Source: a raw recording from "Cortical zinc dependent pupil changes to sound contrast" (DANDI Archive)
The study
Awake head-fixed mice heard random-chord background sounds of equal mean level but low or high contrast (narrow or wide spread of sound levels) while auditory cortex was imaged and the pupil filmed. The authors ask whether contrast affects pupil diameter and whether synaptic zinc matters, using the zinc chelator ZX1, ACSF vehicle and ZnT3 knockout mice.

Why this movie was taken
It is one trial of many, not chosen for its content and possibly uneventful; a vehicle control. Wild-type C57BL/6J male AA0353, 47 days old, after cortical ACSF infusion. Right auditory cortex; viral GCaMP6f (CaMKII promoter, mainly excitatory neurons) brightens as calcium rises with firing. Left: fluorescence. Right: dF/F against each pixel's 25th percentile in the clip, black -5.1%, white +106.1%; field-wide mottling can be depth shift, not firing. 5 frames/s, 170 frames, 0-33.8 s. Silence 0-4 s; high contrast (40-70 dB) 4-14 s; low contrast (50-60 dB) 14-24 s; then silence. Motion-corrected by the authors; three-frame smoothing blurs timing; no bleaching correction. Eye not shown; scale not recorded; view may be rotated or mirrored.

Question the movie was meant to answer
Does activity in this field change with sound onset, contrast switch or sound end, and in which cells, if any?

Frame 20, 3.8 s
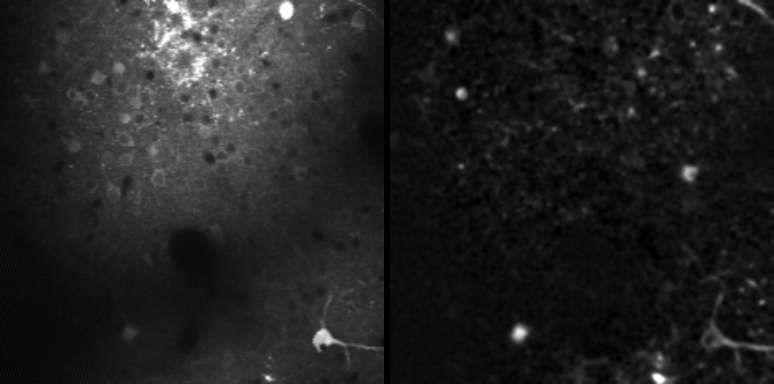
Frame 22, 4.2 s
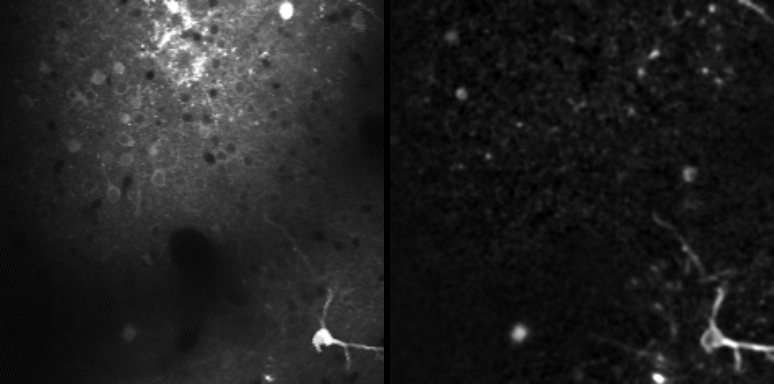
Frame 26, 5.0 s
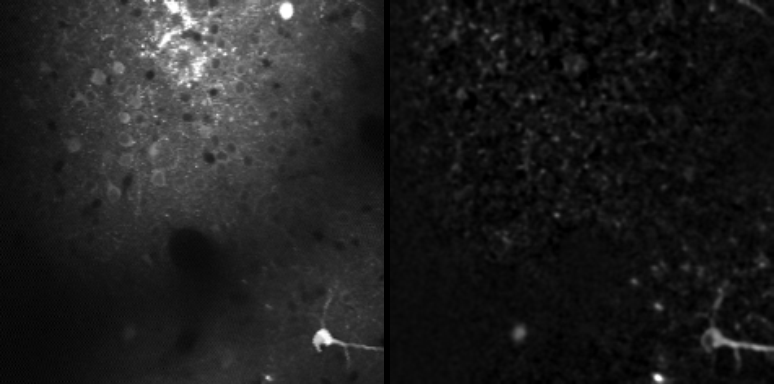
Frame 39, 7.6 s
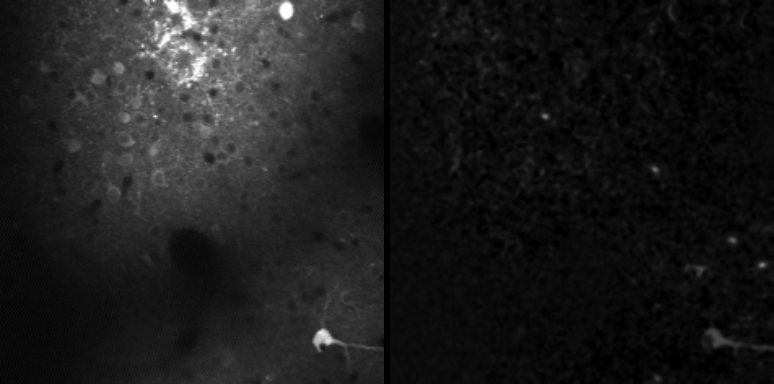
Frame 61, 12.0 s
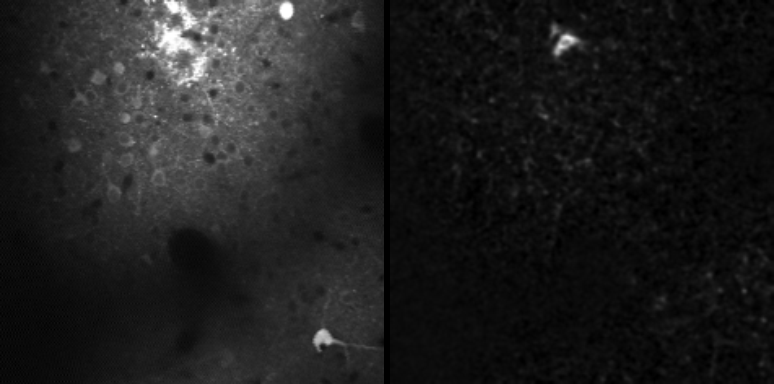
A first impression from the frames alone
One ring-and-core structure may activate in stages: core first, ring surround about 3 s later, adjoining patch another 3-4 s later. Seen: a faint round glow fills the core at 4.8-5.0 s, centred where the ring later lights. The ring then rises on one side at 7.8 s, peaks at about 8.2 s and spreads weakly to the far side, and the adjoining patch lights at 11.4-12.4 s with the ring quiet. The patch area lights again at 27.2-27.4 s. The notes treated the 5.0 s outline as a surfacing soma and did not link it to the ring. The ring is wider than nearby somata, and the raw structure stays in place. Established: astrocyte calcium moves between compartments over seconds, and dendritic branches can have independent calcium events. Inference: this could be one glial cell with leaky indicator expression, compartmentalised dendrites around a heavily labelled cell, or an abnormal cell at the injection site. The core rises about 1 s after sound onset, but once only. The core glow coincides with neuropil mottling, so it could be drift.

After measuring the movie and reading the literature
Neighbouring bright patches flash separately, not in stages
In one bright spot of mouse auditory cortex a faint central glow, a partial ring flash and a neighbouring flash occurred seconds apart, but that order was seen once in one recording and the neighbouring flash later came back without the others, so separate events fit better than one staged process.

The deciding test, whether the order repeats over trials, could not be run: only one trial of this mouse was available. What follows rests on one structure in one movie.

The first reader linked a glow in a dim core, a ring flash around it and a flash next door, and suggested one structure activating in stages. The events are there; the link is not supported.

The core glow is weak: +11.5% at 5.0 s. A general focus shift is unlikely, since 27 other dim soma-sized blobs averaged -0.04% and shift plus blur explained 2% of the change. But its surround dimmed with it, 3.1% of 260 nearby discs jumped as much then, and 29% of 96 discs reached its size at some time. It may be a dim cell firing, or a local shift; a link to sound onset cannot be judged from one trial.

The ring is an incomplete one: a strong crescent (+94%, peak 8.2 s), a weaker far side (+31%) and an almost silent south-east. The far side follows by 0.29 s, one to two frames, in one event. My within-cell controls disagree (0.02, 0.1 and 2.0 s), so this lag is unexplained. The core rises slightly (+3.6%) with the ring, more than 98% of surround discs do, so some link between those two parts is not excluded.

The patch fired twice. In 2 of 2 patch events neither the crescent, the far side nor the core rose beyond the surround, and during the 1 ring event the patch rose only 1.9%. Crescent and patch share no pixels and their traces are uncorrelated. One of the two patch events began within 0.1 s of two nearby somata, in a field-wide rise where coincidence is easy. Three unrelated events fall in a chosen order one time in six.

The cell type is untested. Decays of 0.50-0.87 s are ordinary for this field: 38 of 57 other local events decay that fast or faster. Astrocyte work describes brief events as under 5 um and large ones as lasting seconds, and a process-to-soma direction. The bushy look beside a vessel-like gap keeps glia possible. A single neuron is unlikely, given rare branch-specific events in V1 tufts (PMC6974354). I infer several heavily labelled processes active separately.

Temporal smoothing, the fixed baseline and cropping would not create the recurrence of the patch alone, but a single plane cannot show which pieces belong together. None of 40 large events in five other mice looked similar. The source paper could not be read.

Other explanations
(1) Glial cell with leaky expression and independent local events: about 20%. For: bushy granular cloud around a dim core beside a dark vessel-like gap; 0.29 s delay; PMC11089000 reports substantial local astrocyte activity. Against: decays of 0.50-0.87 s over 200-330 displayed pixels; PMC5524333 describes brief (<2 s) microdomains as <5 um and global events as lasting seconds; patch coincides with neurons at 27 s. No scale or marker, so kinetics alone do not exclude it. 
(2) One structure firing core, ring, patch as a program: about 3%. For: the order occurs once (1 of 1). Against: any given order of three unrelated events has chance 1 in 6; the second patch event has no ring or core before it; core-first is the reverse of the process-to-soma direction in PMC11089000 and PMC10278990. 
(3) Overexpressing or abnormal tissue as sole cause: about 5%; may explain brightness (baseline 870-1390 against 574 neuropil). PMC11265795 microwaves differ: 200-300 um, 5-25 um/s, plateau-like, none in neocortex. 
(4) Movement or focus shift: about 2% for ring and patch. For the core glow alone about 20%: a local tissue shift is not excluded because the annulus dims 2-4%. 
(5) Sound-onset response in the core: cannot tell; one trial.

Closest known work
Nearest opened: PMC6974354 (passages): awake mouse V1 layer 5 tufts, mostly global events, <3% branch-specific and these of smallest amplitude. Same: GCaMP6 local events in awake cortex; differs: here strong unshared events, which argues for more than one cell. 
PMC5524333 (opened, passages): astrocyte GCaMP6f, small fast microdomains, waves in processes, slow global events; ours are large and fast, cell type unknown. 
PMC11089000 (opened, passages), PMC10278990 (opened, passages): astrocyte calcium moves from distal processes to soma; the proposed order is the reverse. 
PMC4632942 (opened, passages): spontaneous domains within awake V1 astrocytes, hotspots in somata and endfeet. 
PMC11265795 (opened, passages): viral-GCaMP microwaves in hippocampus, not neocortex. 
PMC9233502 (abstract only): tuft and basal dendrites in mouse auditory cortex. 
Left as new: at most one unreplicated 0.29 s delay round an incomplete ring.

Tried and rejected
Drift or blur for the core: gradients plus Laplacian explain 2%; local shift not excluded. Saturation: negligible. Hidden ring or core event during patch events: none above the surround once patch pixels are masked; the earlier unmasked ringE +10.7% and ringW +12% are field-wide rise and patch overlap. Shared activity: seed maps show three unlinked regions, while the patch seed limited to the 27 s event recovers a nearby soma and dendrite, so the method finds links. 
Lag controls, not decisive: two same-cell comparisons gave 0.02 s and about 0.1 s, but a third point taken as a dendrite of the 4 s cell differed from its soma by 2.0 s (3.82 against 5.84 s), perhaps another event or cell, so I withdraw the claim that 0.29 s exceeds within-cell lags. Row timing cannot exceed the 0.2 s frame. The bootstrap covers pixels only. 
Data processing: temporal smoothing widens rises and blurs decays, but is the same everywhere and cannot make a 3 s order or a patch that recurs alone; the lag is 1-2 frames, so its value is imprecise. A single optical plane cannot show whether the pieces belong to one cell, and the 34 s excerpt holds too few events to test order. The per-pixel 25th percentile scales amplitudes. A check failed part-way and was repeated.

